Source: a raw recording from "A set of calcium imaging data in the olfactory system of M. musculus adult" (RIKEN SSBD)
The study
The authors use in vivo two-photon GCaMP imaging at several levels of the adult mouse olfactory system, comparing activity during different kinds of nasal airflow and during odors at several dilutions.

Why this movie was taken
It is one of many recordings in that comparison: olfactory bulb mitral/tufted cells (dendrites in glomeruli, inferred), amyl acetate 1:10000 (inferred from the file label), periodic airflow with one artificial sniff per 0.6 s (inferred). A similar entry uses continuous airflow; the caption assigns this file to periodic. GCaMP (variant not recorded) brightens when calcium rises. Both panels show the same 509 x 24 µm strip. Top: gray fluorescence, lightly smoothed. Bottom: dF/F against the mean of 41-46 s, blurred by 4 µm: black no change, red +30%, yellow +80%, white +150% or more, blue -25%, cyan -50%. The 188 frames, 0.106 s apart, each average 3 scans and cover 41.0-60.8 s of a 315 s recording. Stimulus times are not recorded; the first of six odor presentations is inferred to start at about 48 s. There is no breathing trace and no motion or bleaching correction; detector offset is not subtracted. Nobody chose this recording for what it shows.

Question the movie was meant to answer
Does the calcium signal along this strip change during periodic airflow and around the inferred odor time, and if so where, when and in which direction?

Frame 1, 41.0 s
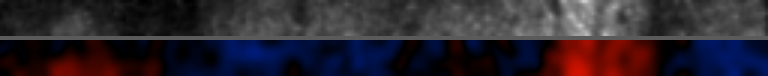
The strip probably crosses several glomeruli of the olfactory bulb, where axons of sensory neurons sharing one odorant receptor excite the apical dendrites of mitral and tufted cells. Calcium enters these dendrites through synaptic receptors and voltage-gated channels during input and spiking, and GCaMP brightens in response, with a lag that smooths fast firing. Periglomerular and short-axon cells inhibit the same circuit, so neighbouring glomeruli can move in opposite directions. In other work, many olfactory sensory neurons also respond to the mechanical force of airflow, so artificial sniffs alone may drive this network. The recording asks how amyl acetate, expected near 48 s, changes that activity.

Before that time, calcium is already uneven. The domain with the brightest neuropil is about 15-20% above its own 41-46 s mean across some 70 µm, a plausible width for one glomerulus, and a dimmer domain far along the strip is raised more weakly. Much of the tissue between and beyond them is slightly below its mean. Because the reference includes this moment, the pattern shows momentary departures from average, not resting calcium. Sniff-driven input or spontaneous bursting could explain it, and tissue motion could contribute; one frame cannot separate these.

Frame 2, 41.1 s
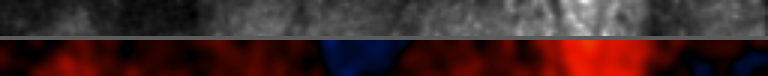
Calcium is rising together across much of the strip within about 0.1 s, as expected if many glomeruli receive a common input. The brightest domain, already raised, climbs to roughly 25-30% above its mean across nearly its full width, so its dendrites probably share one excitatory drive. Much of the tissue in the middle of the strip moves from slightly below its mean to slightly above it.

One domain about 50 µm wide stays below its mean while its neighbours rise. Its mitral and tufted cells may receive weaker or later input, or be held down by local inhibition. This uneven response argues against a simple overall brightness change, though a shift in focus could still contribute. An artificial sniff is a plausible driver well before the inferred odor time, but only repeats about every 0.6 s would support that.

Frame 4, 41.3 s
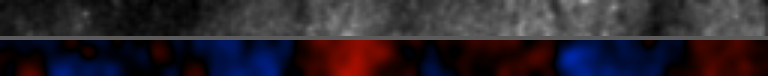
Calcium peaks at different times in different domains, so the shared rise at 41.1 s is breaking into a sequence. The brightest domain falls from roughly 25-30% above its mean to about 5-10% below it within 0.2 s, while the domain that was held low climbs to about 15% above. Between these states, at 41.2 s, both were raised by about 10%, so one was falling as the other rose. Later input to this late domain now looks likelier than weak input or lasting suppression; release from inhibition is also possible. In other work, the glutamate input that each inhalation drives onto mitral and tufted dendrites differs in onset latency between glomeruli (PMC8059884).

Two dimmer regions toward the opposite end from the brightest domain also drop below their means, while the farthest domain beyond it, which peaked at 41.2 s, is still slightly raised. A fast GCaMP variant could fall this quickly, since GCaMP6f decays in about 150 ms (PMC7378796). Tissue movement in depth may still contribute, although the brightest domain's fine texture stays in place as it dims. Repetition at 0.6 s remains the test of sniff locking.

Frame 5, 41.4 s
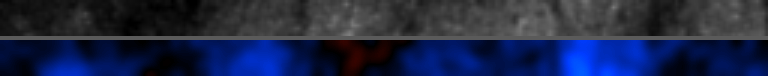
Calcium is now falling across nearly the whole strip, as expected if a shared excitatory drive has ended and pumps and exchangers are clearing calcium from the dendrites. The late domain drops from about 15% above its mean to its mean in 0.1 s, while the brightest domain sinks further, to roughly 20% below. The two dimmer regions also deepen, and the middle of the strip and the farthest domain slip from slightly raised to slightly below their means.

The late domain remains among the highest, so the staggered timing survives beneath the common fall. It lies more than 100 µm from the brightest domain, with other tissue between them, but short-axon cells extend processes to many glomeruli (PMC7304284), so lateral inhibition between the two remains possible. Values below the mean need not indicate inhibition, because the reference includes active moments. A fall this broad could also include movement in depth. If sniffs drive the sequence, the shared rise should return near 41.7 s.

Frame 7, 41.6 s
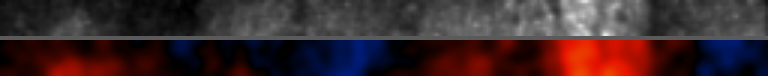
The shared excitatory drive has probably returned, since calcium rises in several separate domains at once after a trough in which even the late domain fell below its mean. Between 41.5 and 41.6 s the brightest domain jumps from roughly 15% below its mean to about 30% above, across nearly its full width. The outer of the two dimmer regions climbs to about 10-20% above, while the other recovers only to near its mean.

The late domain again stays low, about 5-10% below, as it lagged at 41.1 s, so its delay now looks like a repeated property of its input. If so, it should rise next, as the brightest domain falls. The brightest domain was already raised at 41.0 s, so this second rise comes roughly 0.5-0.6 s later, which fits the artificial sniff. Two cycles do not prove locking. The jump is within reach of a fast GCaMP variant, but sniff-linked movement in depth could add to it. No odor is expected yet.

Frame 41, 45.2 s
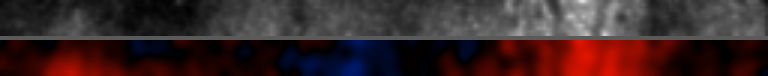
The glomeruli are in a steady rhythm before any odor is expected: six artificial-sniff periods after 41.6 s, calcium has returned to a similar pattern. The brightest domain is again about 20-25% above its mean and the outer dimmer region about 10-20%, while the late domain remains slightly below. The brightest domain has risen in every intervening cycle, by about 15-30%, so the 0.6 s repeat now strongly favours sniff locking over irregular bursting.

The other domains follow each sniff less evenly. The dimmer domain beside the late one reached almost 30% at 42.3 s but under 10% at 44.2 s, and at 44.7 s it jumps to about 20%, one frame after the brightest domain rises. It stays raised as the brightest falls. The late domain peaked near 18% at 43.7 s, yet gets only a weak, brief rise at 44.8-44.9 s, before calcium dips throughout by 45.0 s. Different sensory input latencies, perhaps shaped by local inhibition, could produce this order. Fine texture stays in place, but sniff-locked movement in depth could still add to the fast swings.

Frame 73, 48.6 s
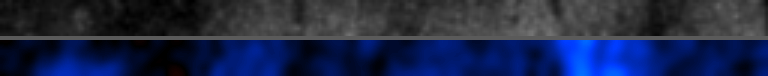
The glomeruli are still following the artificial sniff, with no odor response by 48.6 s. The brightest domain, now about 25% below its mean, is in the trough of its cycle, as it was one sniff period earlier at 48.0 s. It rose to about 20% above its mean at 48.2-48.3 s, much as at 45.2 s. The outer dimmer region rose with it, the domain beside the late one followed at 48.3 s, and the late domain reached about 11% at 48.4 s as the brightest was falling. This keeps the earlier order, though the late domain's rise is stronger than at 44.9 s and so varies between sniffs.

The odor may not have reached the epithelium, or these glomeruli may respond weakly to amyl acetate. The trough is no deeper than earlier ones, which ran from about 20 to 28% below the mean, so calcium clearance between sniffs explains it without odor-driven inhibition. The next rise, expected near 48.8 s, is a better test.

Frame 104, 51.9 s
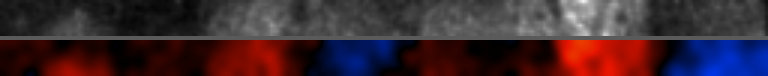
Two glomerular domains have just given a very strong odor-timed response and are now below their starting level. At 48.7 s calcium in the late domain and in the farthest domain, beyond the brightest one, leaps from slightly below the mean to about 95% above within 0.1 s. Both reach 150% or more by 48.8-48.9 s, where the display saturates. They fall to roughly 80% and 50% by 49.3 s, then peak again near 49.5 s, one artificial sniff later. The tissue between the late and brightest domains also rises, by about 40-70%, with a strip about 14 µm wide reaching nearly 100%. Amyl acetate probably drives the sensory axons of these glomeruli over two sniffs. The late domain, normally about 0.15 s behind the brightest, now rises no later, so strong input advances its timing.

The brightest domain does the opposite: its rises due near 48.8 and 49.5 s stop just below its mean, and the outer dimmer region and the domain beside the late one are also weakened. Inhibition between glomeruli, reduced transmitter release from their own axons or a change in airflow as odor entered could each do this. All three recover at 50.0-50.1 s, in phase with the earlier sniffs.

The late domain keeps a shoulder of about 45% until 50.1 s, and both strong responders are below their means by 50.4 s. Around 51.3-51.9 s they stay low, the late domain by about 5-15% and the farthest by 10-25%, while the brightest swings fully from -20 to +35%. Adaptation of input, lingering inhibition or a calcium-activated after-potential could cause this undershoot; uniform bleaching cannot, because the other rhythms are intact.

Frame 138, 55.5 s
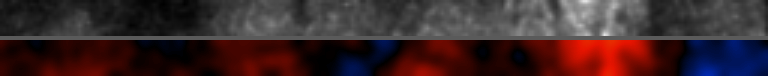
The two glomerular domains that responded to the odor have not fully recovered about five seconds later, although they are slowly climbing back. The farthest domain's cycle average has risen from about 17% below its mean near 51-52 s to about 13% below, and in this cycle it moves between about 20 and 7% below. The late domain averages about 8% below. Reduced sensory drive after the strong odor response, lingering inhibition or an after-potential in the mitral and tufted dendrites could hold them down. Gradual recovery argues against bleaching, and a focus shift would have to affect mainly these two domains.

Neither is silent. The late domain's calcium just reaches its mean at 53.2 s and 54.4 s and comes close at 55.0 s, each time as the brightest domain falls, so its delayed sniff drive survives on a lower level.

Elsewhere sensory drive is as strong as before the odor. The brightest domain falls from about 35% above its mean at 54.9 s to roughly 20% below, then rebounds to about 30% between 55.3 and 55.4 s. The outer dimmer region rises with it, while the domain beside the late one follows at 55.5 s, preserving the earlier order.

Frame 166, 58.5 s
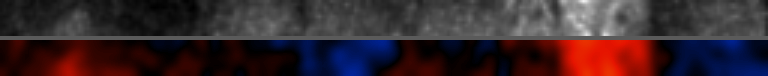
The two glomerular domains that answered the odor are still low almost ten seconds after that response began, but their sniff-by-sniff peaks keep recovering. The farthest domain climbs from about 20% below its mean at 57.7 s almost to its mean by 58.0 s as the brightest domain falls, whereas its peaks near 53 s stopped more than 10% below. The late domain briefly passed its mean at 56.2 s and comes within a few percent of it at 57.9-58.0 s, so its dendrites still receive weak, delayed input. A returning excitatory drive or fading inhibition could produce this slow recovery, and bleaching would not.

Elsewhere sniff drive remains strong. The brightest domain drops from 25-30% above its mean to about 27% below at 58.3 s, then regains that height by 58.5 s. The outer dimmer region rises with it, and the domain beside the late one lags, peaking at 57.9 s. The broad trough could include movement in depth, but movement shared by the strip would not depress these two domains alone. The timing ties the low level to the preceding odor response, without showing which mechanism sustains it.

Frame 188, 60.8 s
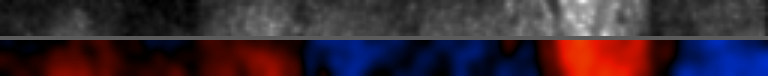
The late glomerular domain's delayed rises are growing again, so the depression that followed the odor response is fading. Its peaks pass its mean slightly at 59.2 and 59.8 s and reach about 6% above at 60.4 s, as the brightest domain falls from about 25% above to 14% below. Its cycle average is still about 5% below, so recovery is incomplete, and sniff-to-sniff variation adds to any one peak. The farthest domain behaves similarly but lower: its peaks come within 2-5% of its mean, its troughs remain near 20% below, and it ends the movie about 14% below in a low phase of its cycle.

The sniff order otherwise holds: the brightest domain and outer dimmer region lead, and the domain beside the late one peaks at 60.4 s. After a shared trough at 60.6 s, the brightest domain rebounds to about 30% by 60.8 s, no weaker than before the odor. The movie therefore shows a sniff-locked, staggered rhythm, a strong odor-timed excitation confined to certain domains, weakened rises in others at the same moment, and a slow recovery from depression in the two strongest responders.

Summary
Sensory axons probably drive mitral and tufted dendrites in glomeruli with each artificial sniff, and GCaMP reports the resulting calcium. The brightest domain rises about every 0.6 s, as at 41.1, 41.6 and 45.2 s. The domains are staggered: the outer dimmer region rises with the brightest, the one beside the late domain about 0.05 s later, the farthest about 0.1 s later and the late domain about 0.15 s later.

At 48.7 s the late and farthest domains leap from near their means to 150% or more within about 0.2 s, and peak again near 49.5 s. Tissue between the late and brightest domains rises by 40-70%, or nearly 100% in one narrow strip. Meanwhile the brightest domain's two rises stop just below its mean, and the two dimmer regions weaken. Normal rhythm returns there at 50.0 s, in phase, while the two strong responders fall below their means by 50.4 s and recover slowly.

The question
The movie answers this clearly. Calcium changes with periodic airflow almost everywhere along the strip, with the brightest domain swinging from about -25 to +30%. In the same strip under continuous airflow, this 0.6 s rhythm almost disappears.

Around the inferred odor time there is a large increase in the late and farthest domains and the tissue between the late and brightest ones, from 48.7 to about 50.3 s, with a simultaneous decrease in three other domains. Afterwards the late and farthest domains average about 11% and 17% below their means at 51-52 s, and still 5% and 10% below at 59-61 s. The continuous-airflow recording shows the same responders, from about 49.0 s. Amyl acetate is therefore the likely cause, although odor timing is not recorded and no blank trial is available.

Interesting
1. Odor excites the domains that respond modestly and late to sniffs, and weakens the domain that follows sniffs best. Interglomerular inhibition could do this, but in other work most suppressed mitral and tufted responses came with reduced glutamate input (PMC8059884), and airflow may change during odor. The pattern is certain, its cause unknown. Blank-odor trials with a pressure trace and glutamate imaging would separate these.

2. The late domain loses its lag when odor drives it, rising at 48.7 s no later than the brightest domain was due. Stronger input probably brings its dendrites to threshold sooner in the sniff. I am moderately confident, because frames are 0.1 s apart and the odor's arrival may set this timing; faster imaging over several dilutions would test it.

3. The strongest responders stay depressed for about ten seconds. Adapted input, lingering inhibition or after-potentials could explain this; recovery and stable neighbours argue against bleaching. A smaller, slower decrease appears under continuous airflow. Averaging all six presentations, with and without local GABA receptor block, would test the mechanism.

